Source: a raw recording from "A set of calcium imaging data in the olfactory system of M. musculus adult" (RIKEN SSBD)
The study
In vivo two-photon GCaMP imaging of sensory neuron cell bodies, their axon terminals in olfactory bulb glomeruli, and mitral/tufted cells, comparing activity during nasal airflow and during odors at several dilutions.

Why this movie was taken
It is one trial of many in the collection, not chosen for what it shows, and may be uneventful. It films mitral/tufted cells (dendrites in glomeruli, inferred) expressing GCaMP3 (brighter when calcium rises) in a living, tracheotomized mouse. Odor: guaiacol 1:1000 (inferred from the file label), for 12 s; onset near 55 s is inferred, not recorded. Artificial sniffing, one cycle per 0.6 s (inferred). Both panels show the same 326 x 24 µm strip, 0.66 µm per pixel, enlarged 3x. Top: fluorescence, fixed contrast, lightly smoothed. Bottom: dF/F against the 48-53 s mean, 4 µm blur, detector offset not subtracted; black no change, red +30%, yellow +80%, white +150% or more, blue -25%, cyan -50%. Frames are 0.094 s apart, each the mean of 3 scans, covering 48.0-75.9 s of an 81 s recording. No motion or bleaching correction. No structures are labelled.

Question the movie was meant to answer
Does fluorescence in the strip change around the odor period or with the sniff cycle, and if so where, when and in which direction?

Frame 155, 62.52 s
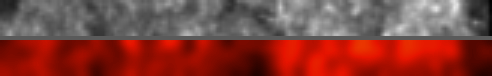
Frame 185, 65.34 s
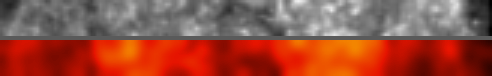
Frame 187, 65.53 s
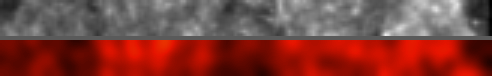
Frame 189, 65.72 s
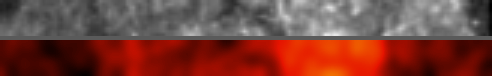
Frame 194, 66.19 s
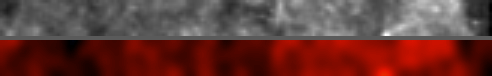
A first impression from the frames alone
Odor splits neighbouring glomeruli into different sniff phases that were synchronous under airflow alone. Before odor, glomeruli brighten together within a sniff. During odor the first responder crests 0.15-0.2 s before the brightest glomerulus, about a quarter to a third of a cycle, and one dims while the other still brightens (for example 65.53 and 65.72 s). Stronger drive may reach threshold earlier, while weak drive or recruited inhibition delays the neighbour. The same glomerulus would then carry airflow at one phase and odor at another, which could help downstream neurons separate the two. The earlier summary reports the shift in the other trials.

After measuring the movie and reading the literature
Odor splits neighbouring glomeruli within the sniff
Two neighbouring units of a mouse's smell centre pulse nearly together in plain air, but during an odor one pulses about a quarter of a sniff before the other, in 4 of 4 trials of one imaging field.

The mechanism could not be tested: there are no dilutions, drugs, airflow trace or calcium-insensitive channel. What can be tested is the timing, for one pair of neighbouring glomeruli in one field over four trials.

Air is drawn through the nose every 0.6 s and the glomeruli pulse with it. In plain air the pair peaks 5-22 ms apart, although 2 of 20 short windows stray beyond 60 ms in the opposite direction. During guaiacol the first responder moves earlier in the sniff and its neighbour later. The lag becomes 164 +/- 5 ms, 27% of the cycle, in 4 of 4 trials, growing from about 140 to 185 ms. Every one of 32 separate odor windows exceeds 60 ms; none of 20 air windows does. The frames the first reader chose show it by eye.

Averaging three scans per frame does not create or distort such a lag, and neither display gamma nor region choice changes it. Motion along the strip is far too small; vertical motion and focus are less well tested. Spill between the pair would shorten the lag rather than make it, although the early signal does spread into the dim gap on the other side of the first responder. A saturating indicator only delays in my models, by at most 64 ms. It cannot advance the first responder but could supply part of the neighbour's delay. The steepest rise moves as well as the peak.

So the observation stands, and a neural origin is the best reading. The proposed cause is only partly supported. Across four glomeruli the strongest responder is the only one to advance and the weakest is the latest. Yet within trials the first responder and a second glomerulus tend the other way, later when stronger, in 4 of 4 trials each, mostly without significance. Receptor-neuron latency is an equally simple account: glutamate input already differs in latency between glomeruli. A third glomerulus slips by about 40 ms at odor onset and stays late, which may be a pump offset, so absolute shifts are less certain than the difference.

It is very unlikely to be new. The nearest paper I opened shows mitral cells advancing with odor relative to air. The likely source, Iwata, Kiyonari and Imai 2017, is titled 'Mechanosensory-based phase coding of odor identity in the olfactory bulb'; I could not open it. From memory it reports this phase shift and its stability across concentrations. The one loose end is the late airflow rhythm after odor, at about 10%.

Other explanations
1) Indicator kinetics or saturation: under 5% for the whole split. In toy models a saturating sensor on a raised floor only delayed the rhythm, by 0-64 ms. It cannot advance C, but could supply more than half of E's 95-107 ms delay. Other kernel constants moved phase by -77 to +42 ms, so opposite kernel changes in the two glomeruli would be needed.

2) Motion or focus: under 5%. Sniff-locked displacement is <=0.06 display px (about 0.013 µm), with imposed 2 px shifts along the strip recovered as 1.6-2.1, but a 1 px vertical shift was recovered only as 0.2-0.3, so that axis is poorly tested. The dark right edge moves only 0.2-1.3 grey levels. Depth is not excluded without a second channel.

3) Spill of light. Subtracting 10-30% of C from E lengthens the lag; assuming the opposite sign leaves 116-149 ms. C's odor phase does appear in the dim gap beside it. C's rhythm falls to about a third after odor while E's persists, so C's air signal is not mostly E.

4) Averaging and projection. Each frame is the mean of 3 scans; synthetic signals sampled that way returned 0 for 0 ms and 164 for 164 ms. Display gamma and ROI choice do not matter. Strips are spatial means, so cell types inside a glomerulus cannot be told apart.

5) Pump timing. A ~40 ms common jump could explain A, and leaves absolute shifts uncertain by that much, but not the C-E difference.

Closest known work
Nearest opened: PMC7378796. Putative mitral cells fire earlier with odor than in air (206.7 vs 268.6 ms after inhalation), graded with evoked rate; putative tufted cells keep their timing (160 vs 150 ms). Same: odor moves phase from the air baseline. Differs: single cells by electrode, not neighbouring glomeruli; no synchrony in air followed by a split. What is left relative to it is only the opposite movement of two neighbours seen together, which the 2017 paper very likely already covers.

Iwata et al. 2017 (not in PMC, not opened): very likely the same data and claim. If its phase is concentration-invariant, as I remember, that opposes the first reader's prediction that the split grows with concentration.

PMC6597857 (opened): mitral/tufted inhalation responses vary in latency beyond their input; single inhalations at 0.25 Hz.

PMC8059884 (opened): glutamate input to mitral/tufted dendrites differs in latency between glomeruli; supports feed-forward timing.

PMC12506969 (opened): cites the 2017 paper.

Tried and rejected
Symmetric saturation model: zero by construction, replaced by asymmetric drive. First motion script failed. E onset threshold: about 0.4-0.9 s after C but noise-dependent, so not used as a latency. Post-odor C-E lag (about 100 ms): not used, as C is only 1.2-1.9 grey levels. Overlapping sniff windows replaced by non-overlapping ones. Air plus added odor vector: descriptive only. Drive against phase within trials: did not support the drive account in C or B. Dilution, GABA and second-channel tests: no data.

